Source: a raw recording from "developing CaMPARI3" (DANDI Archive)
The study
CaMPARI is a fluorescent calcium sensor that violet light converts permanently from green to red while calcium is high; its fluorescence also dims reversibly on binding calcium. CaMPARI1 and candidate variants were expressed in mice with viral vectors and compared by two-photon imaging of living visual cortex.

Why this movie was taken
It is one of many recordings for that comparison. Mouse phpV10-6 (P60) expresses CaMPARI1 variant 10 after retro-orbital injection of a PHP.N-capsid virus; depth 60 µm by the recording's name, 950 nm excitation. It was recorded during visual stimulation, type and timing not stored. Left: fluorescence (darker means higher calcium). Right: same area, fall below each pixel's 85th percentile in this clip, in noise units from 1 (black) to 21 (white). Clip 0 to 59.6 s, 150 frames, 0.4 s apart, each averaging 12 raw frames (1458-3257 of 9640). A 172x172 px crop of 512x512, enlarged 2-fold, smoothed in space and time; scale not recorded. Crop and excerpt were placed using the authors' traces to include their clearest local dip, so not a random sample. Motion and bleaching are uncorrected; noise, tissue movement, bleaching, stray light or vessel shadows can also show on the right.

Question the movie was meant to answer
Does this variant's fluorescence change during visual stimulation, and if so where, when, and is the change local or field-wide?

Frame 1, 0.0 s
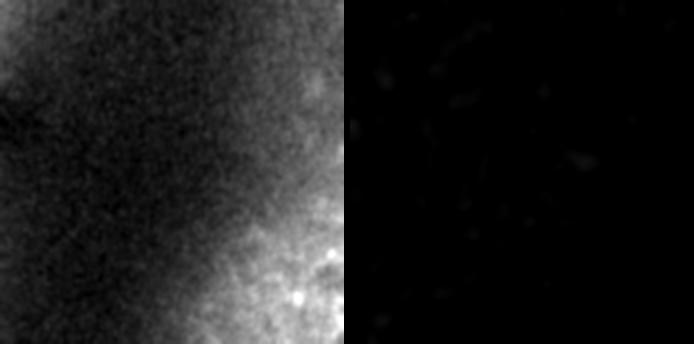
This is upper visual cortex in a living mouse, filmed at a nominal 60 µm, where layer 1 is normally a felt of apical dendrite tufts and incoming axons with few cell bodies. The virus has these cells making CaMPARI1 variant 10. When neurons fire, calcium enters through voltage-gated channels and, at synapses, NMDA receptors; binding dims the sensor, which recovers as pumps clear the calcium. The recording asks whether visual drive produces such dimming, and whether it stays in single processes or spreads through the tissue. Permanent conversion would need violet light, which is not mentioned for this clip.

Sensor signal is strongest in one corner, where fine-textured neuropil holds a few bright spots, perhaps dendrites or boutons cut across, and a small dim hollow that could be a nucleus or a capillary. A broad dim band crosses the rest, probably under or within a surface vessel, since blood carries no sensor and absorbs light; its darkness need not mean high calcium.

The tissue starts near its bright reference: the dip map is almost empty, with only faint, scattered patches at noise level. That fits low calcium, although uncorrected bleaching would also make the early frames brightest.

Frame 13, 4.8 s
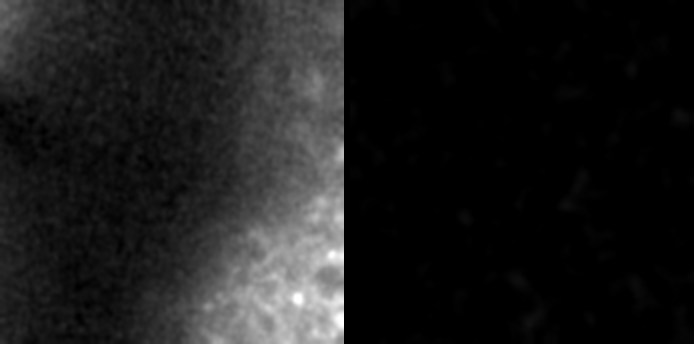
The tissue holds its bright reference for about four seconds, then loses a little light everywhere. From about 4.4 s the signal falls by some 3 to 4% over the best-labelled neuropil, the dimmer neuropil, the labelled tissue beyond the presumed vessel and the vessel band itself. The dip map has only just begun to show this, as a few faint patches. A simultaneous fall of similar proportion in tissue with much sensor and with little is not what a few active neurons would produce. It could be a small shift of the tissue, a change in blood volume over the field, or very widespread weak calcium entry. With stimulus timing unknown, it cannot be tied to vision.

The hollow in the bright neuropil looks rounder and sharper than in the first frame, and smaller hollows beside it are easier to see, probably because the first frame is noisier. They hold their places, as expected of structures with little sensor, such as capillaries cut across, unlabelled cells or nuclei, rather than of processes with high calcium.

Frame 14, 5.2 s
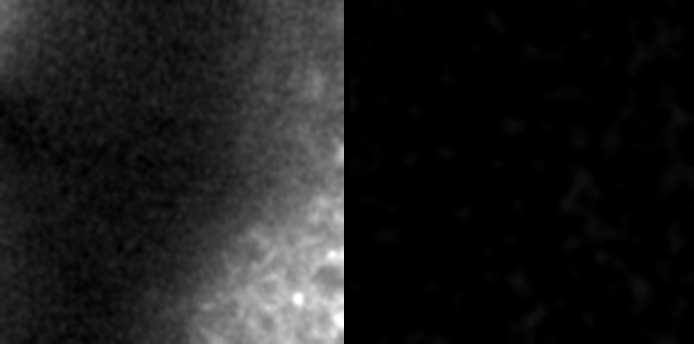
The whole field is now slightly dimmer, so the fall that began about a second ago is real but not selective. The signal sits roughly 3 to 6% below its level at 3.6 s in the bright neuropil, the dimmer neuropil, the tissue beyond the presumed vessel and the vessel band alike. On the dip map the faint patches have become more numerous and partly joined up, mostly over labelled tissue, but the map is scaled to noise and so shows a given fraction more readily where there is more sensor.

Weak calcium entry shared by very many dendrites and axons could do this, if the band's own faint signal comes from neuropil above or below it. A brief change in blood absorption or a small movement of the brain would dim everything together more simply. The bright spots and the round hollow keep their positions, and no cell or process stands out from its neighbours.

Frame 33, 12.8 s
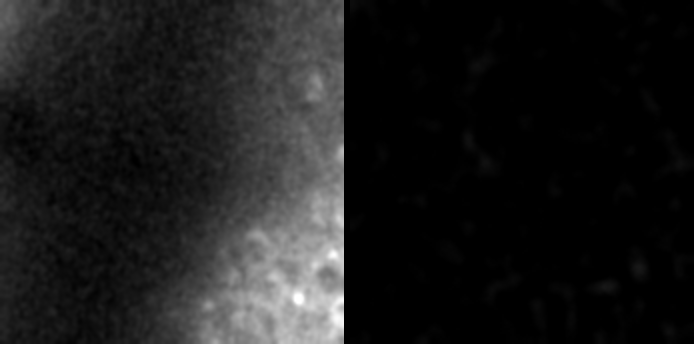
The dimming at 5.2 s has reversed, so it was a brief fluctuation of the whole field rather than the start of a lasting response. The labelled tissue and the presumed vessel band brighten again together by about 7.2 to 7.6 s, which excludes bleaching for that episode. Later faint patches come and go in different places, some over the presumed vessel, where there is little sensor to report calcium. Sustained drive of many dendrites and axons should instead have kept the same labelled tissue dim. Weak or sparse calcium entry below this variant's detection limit remains possible.

At 12.8 s a few patches lie in the bright neuropil near the round hollow, still very weak, and the field as a whole has slipped a few percent since 7.6 s. Bleaching could explain that slow loss. The hollow, a ring of labelled tissue nearer the vessel and a spot in the dimmer neuropil hold position, and their small changes in sharpness are no larger than the frame-to-frame noise.

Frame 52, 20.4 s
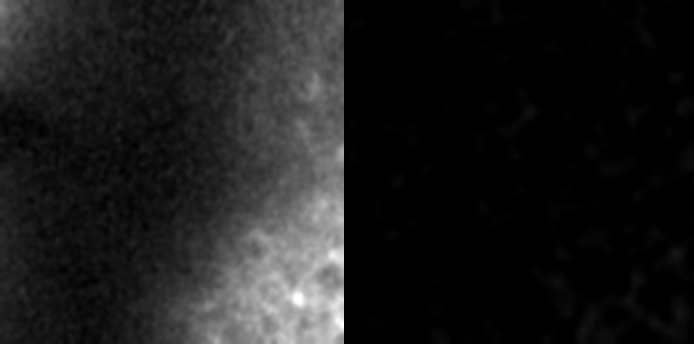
The best-labelled neuropil may be dimming very slightly, but a calcium response is still not established. Until about 16.8 s the faint dips came and went across labelled tissue and presumed vessel alike, as noise would. From 18.0 s more of them fall in the bright neuropil, and by 20.4 s they form a loose network there, still near the bottom of the scale. One lies on the bright spot beside the round hollow, which looks fainter, while the brightest spot nearby barely changes.

Weak calcium entry into some dendrites or axons could give this uneven pattern, since sensor-free hollows cannot report calcium. A small change in depth would also dim fine bright structures and leave gaps between them, and a small labelled spot near the vessel edge had already blurred after 14.0 s without a clear dip. Calcium would be the better reading if the same processes deepened together and then recovered while the hollows stayed sharp.

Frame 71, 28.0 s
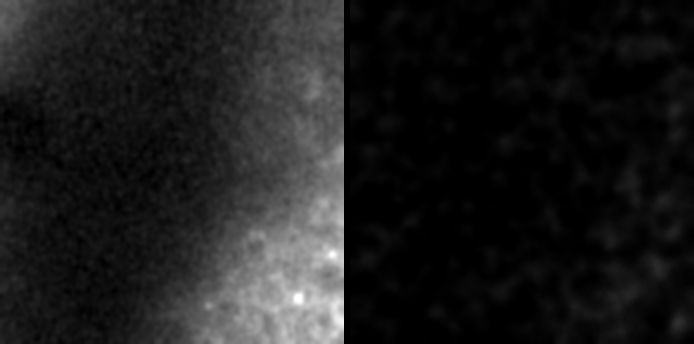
The tissue has stepped down in brightness and stayed there, but the loss is shared by the whole field. Most of it comes between about 22.4 and 24.0 s, when the bright neuropil, the dimmer neuropil, the tissue beyond the presumed vessel and the vessel band each lose roughly 2.5 to 4%. They then change little to 28.0 s. The faint dips show best over labelled tissue, where a small fraction is easiest to detect, and shift in fine pattern with no single process deepening steadily.

Bleaching under steady illumination should be gradual, so it does not by itself explain a step lasting under two seconds. A similar loss over a band with little sensor fits a change in light reaching or leaving the tissue, as blood volume or a small brain movement would cause. Shared calcium entry into many dendrites and axons remains possible if the band's faint signal is out-of-focus neuropil light. The round hollow and labelled spots keep their contrast within noise, so a clear change of focal plane is not seen.

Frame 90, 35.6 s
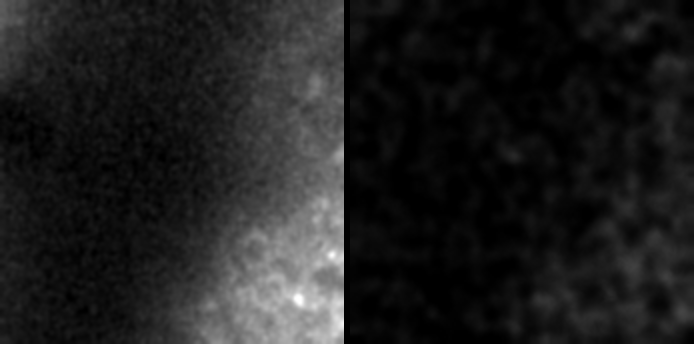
The whole field has dimmed further and slowly, so the joined-up dips do not yet point to a calcium response. The dips stay patchy until 30.4 s, join up in the bright neuropil from 32.0 s, and by 35.6 s form a nearly continuous faint mesh there that reaches into the dimmer neuropil. The presumed vessel seems nearly spared on the dip map, but because the map is scaled to noise this understates its loss. Since 28.0 s the band has faded by a proportion similar to the neuropil, about 3 to 4%.

Gradual, proportional loss everywhere is what bleaching predicts, with slow movement or blood absorption as alternatives. Weak calcium entry into many dendrites and axons is not excluded, but it is no longer favoured by where the mesh appears. The round hollow and the ring nearer the vessel remain clear, so general blurring does not explain the fall. The brightest spot looks smaller mainly because it no longer reaches the display's ceiling as the field dims. No single process stands out; recovery of this mesh would argue against bleaching.

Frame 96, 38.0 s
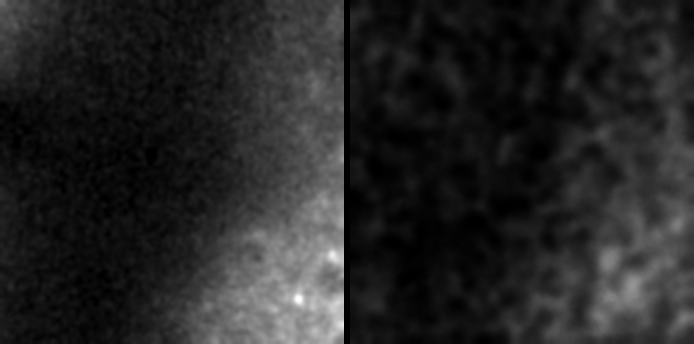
The tissue is now dimming faster than at any earlier point, but nearly all of it together. From 36.8 to 38.0 s the bright neuropil, the dimmer neuropil and even the presumed vessel band each lose about 5 to 6%, and the labelled tissue beyond the band starts to follow. Bleaching under steady illumination should be gradual, so it does not explain this acceleration. The dips look strongest in the bright neuropil between the ring and the brightest spot because a given fraction is easiest to detect where sensor is abundant.

A surge of blood over the field or a movement of the brain would give a shared loss like this. In mouse visual cortex, gratings lower even calcium-insensitive GFP fluorescence, an effect attributed to blood absorbing light (PMC12119086). Widespread calcium entry into dendrites and axons could contribute, if the band's faint signal comes from surrounding neuropil. The ring nearer the vessel can still be traced, and its small hollow has darkened rather than filled in, with some of the stronger dips at the hollow. That could be a local change beginning, but it hardly stands out from the shared fall yet.

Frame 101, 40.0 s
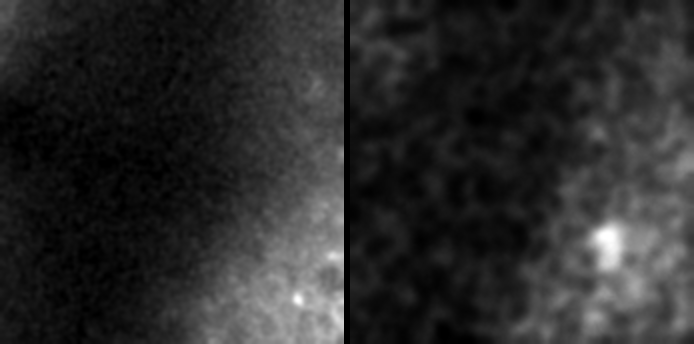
The dimming has now become local: one cell-sized patch falls far below its surroundings, while the rest of the field changes little after 38.4 s. The patch covers the ring nearer the vessel and its small hollow. Between 38.4 and 40.0 s the ring loses about a quarter of its light and the hollow about a tenth, against 2 to 3% in the neuropil around them, far faster than bleaching could act.

This suits calcium entering one firing neuron, with the ring as sensor-filled cytoplasm around a nucleus. As the cytoplasm dims to the level of its surroundings the ring outline should fade, and the hollow should dim too if calcium and sensor reach the nucleus or light from cytoplasm above and below spills into it. Ring-shaped cell bodies in a deeper recording from this mouse dim in the same way, rim and centre together. Movement of just this cell out of the plane remains possible, but the round hollow and bright spots nearby keep their places and contrast. The margin of the presumed vessel does not measurably shift, so a widening shadow is not supported as the cause of the local dip.

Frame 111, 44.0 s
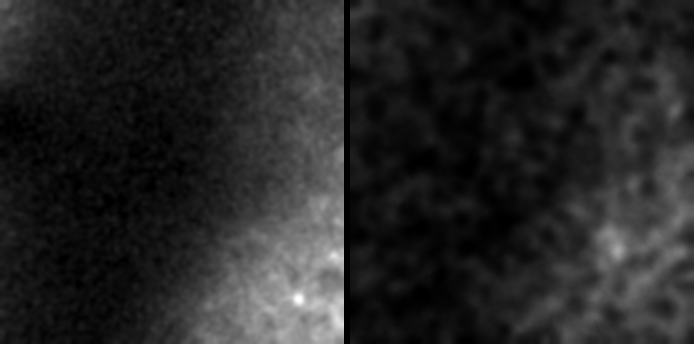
The local patch recovers, so its dimming was reversible and bleaching cannot be its cause. It is deepest at about 40.4 to 40.8 s, has regained roughly half of its lost light by about 42 s, and fades to a weak remnant at 44.0 s. A fall over about two seconds and a return over a few more suit calcium entering one cell, then being cleared by pumps while the sensor releases it. The rest of the field also brightens by some 3 to 4%, including the presumed vessel band, so part of the shared dimming was reversible too; that part need not be calcium.

Movement is less convincing than calcium for the patch but not excluded. The brightest spot and round hollow hold their places and contrast throughout, and the spot in the dimmer neuropil does not change beyond noise. At the patch the hollow is distinct again by about 41.6 to 42.8 s, while the ring around it is only faint and not clearly restored by 44.0 s. A local calcium response is now the better reading, not a proven one.

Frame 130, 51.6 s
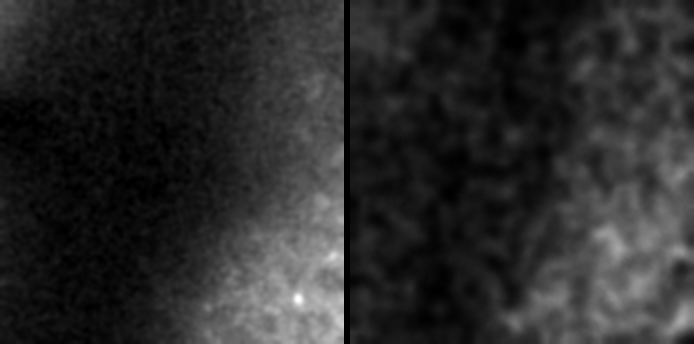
The whole field dims again slowly after the local patch recovers, with no second focal response like the one near 40 s. Dips are weakest around 44 to 45 s, join up across the bright neuropil by 46.4 s, and then hold at a moderate level to 51.6 s while extending into the dimmer neuropil. The presumed vessel band looks weaker on the dip map but loses a similar proportion, some 3 to 5% since 44.0 s. Bleaching would leave such a gradual, shared fall, and a change in blood absorption could add to it. Low calcium entry into many dendrites and axons is possible but nothing here singles it out.

The ring nearer the vessel is visible again at 45.2 s in its old place, as a cell recovering from a calcium transient would be. Its outline softens afterwards and is hard to trace by 51.6 s, without its deep dip recurring. The round hollow may be slightly shallower at 51.6 s and leaves a gap in the dips, so a small movement in depth is possible. The ring's return strengthens the case that the same cell stayed in the imaged plane, though it does not settle it.

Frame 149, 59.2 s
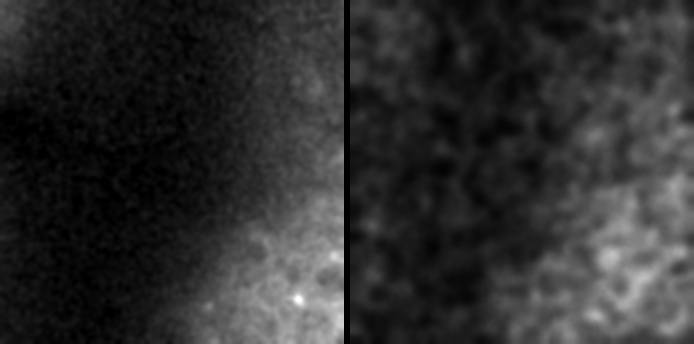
The same cell-sized patch near the presumed vessel dims a second time, at the same ring and hollow, about 14 s after the first. Its dip gathers from 52.8 s, is compact by 54.0 s, deepest near 54.8 s and gone as a distinct patch by 56.8 s. This time the rest of the field hardly changes as it deepens: from 53.2 to 54.8 s the ring and hollow each lose more than a tenth of their light while the neuropil around them stays within about 1%. A focal dip without a shared fall, reversing within about two seconds, is what calcium entering one cell and then being cleared would give. It also shows that the patch does not depend on whatever dims the field. Repeated visual drive could cause it, but stimulus timing is unknown.

Movement of this cell alone could also repeat, but the round hollow and bright spots keep their contrast within noise as the patch dims and recovers. The labelled neuropil dims slightly and broadly by 58.0 s, then begins to brighten by 59.2 s, with a weak dip left at the small hollow. Bleaching, blood absorption and weak shared calcium entry remain possible for that. The movie thus supports a probable local response, not a proven field-wide one.

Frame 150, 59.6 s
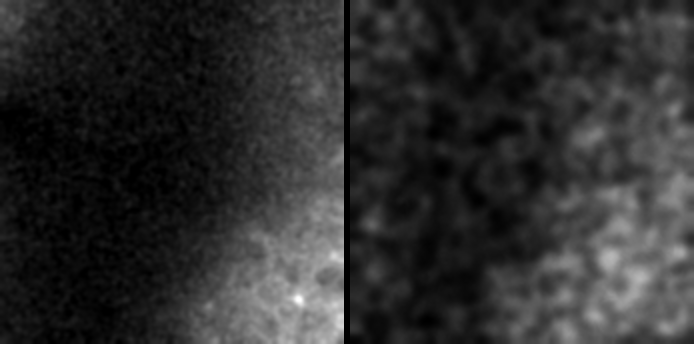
The tissue hardly changes in this last 0.4 s: the labelled neuropil stays moderately dimmer than its reference, brightening by at most about 1%, with only flicker-sized shifts in the dip pattern. The compact dip at the small hollow near the presumed vessel also holds, without deepening into a third event like those around 40 and 55 s. The round hollow and brightest spot keep their places, so no large movement occurs here.

The clip therefore ends before the broad dimming can recover. It amounts to roughly a fifth of the signal, and to a similar fraction over the presumed vessel band, although the dip map makes the band look spared because it holds little sensor. Accumulated bleaching, blood absorption and a slightly different imaging depth could all dim the field in this shared way, and low calcium entry into many dendrites and axons is not excluded. The two reversible local dips are still the best evidence that this variant reports calcium here, probably in one cell. Without stimulus times or motion correction, they cannot be tied to visual drive or fully separated from movement.

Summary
Neurons in this upper visual cortex make CaMPARI1 variant 10. When they are active, calcium enters and dims the sensor, and the sensor brightens again as pumps clear the calcium. The labelled neuropil, probably mostly dendrites and axons, borders a dim band that is probably a surface vessel or its shadow.

Two kinds of dimming occur. One is shared by the whole field, including the presumed vessel band: a brief 3 to 6% dip at about 5 s that reverses by 7.6 s, a step at 22 to 24 s, a faster fall at 37 to 38.4 s that partly reverses near 44 s, and a slow decline throughout, reaching roughly a fifth by the end. The other is local: a labelled ring and its hollow dim well below their surroundings, deepest at about 40.4 to 40.8 s with a weak remnant at 44.0 s, and again at about 54 to 56 s, deepest near 54.8 s. Calcium in one cell is the best reading of the local events. Bleaching, blood absorption and movement could explain the shared fall.

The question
The movie answers this partly. Fluorescence does change, and the clearest biological change is local: a cell-sized patch beside the presumed vessel dims at about 38.4 to 42 s and again at 54 to 56 s, recovering each time. The frames near 40 s show its depth, and 44.0 s shows its recovery. The second dip is the cleaner one, because the surrounding neuropil stays within about 1% as it deepens. A second change is field-wide: bright neuropil, dim neuropil, tissue beyond the vessel and the vessel band lose similar proportions (35.6, 38.0 and 59.6 s), although the dip map, scaled to noise, makes the band look spared. Calcium is probable for the patch and unproven for the shared fall. Without stimulus times, nothing here shows that vision caused either. The excerpt was also chosen for its dip.

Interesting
First, the ring dims as a unit, twice, and its hollow dims with it. It is probably a neuron's cell body, with calcium in the nucleus or cytoplasmic light spilling over it. Ring-shaped cells in a deeper recording from this mouse dim in the same way. If the field is about 300 µm wide, as in a related CaMPARI study (PMC9871923), the patch is about 9 by 14 µm including blur, which suits a cell body. I am fairly sure the site repeats, less sure of the cell type. A nuclear or interneuron marker, with volume imaging and stimulus times, would test this.

Second, the fast field-wide fall at 37 to 38.4 s precedes the first local event but not the second. In mouse visual cortex, gratings lower even calcium-insensitive GFP fluorescence, attributed to blood absorbing light (PMC12119086), so blood flow could mimic calcium here. The presumed vessel's margin does not measurably move, so this is a guess. Dye in the plasma and a calcium-insensitive fluorophore would separate them.

Third, the brightest spot stays conspicuous while surrounding neuropil dims. It reaches the display's ceiling early on, which hides how much it fades, so it need not be unresponsive. It could be a cut process, aggregated sensor or autofluorescent lipofuscin. Unclipped data, spectral imaging, and raising calcium with an ionophore in slices would distinguish these.

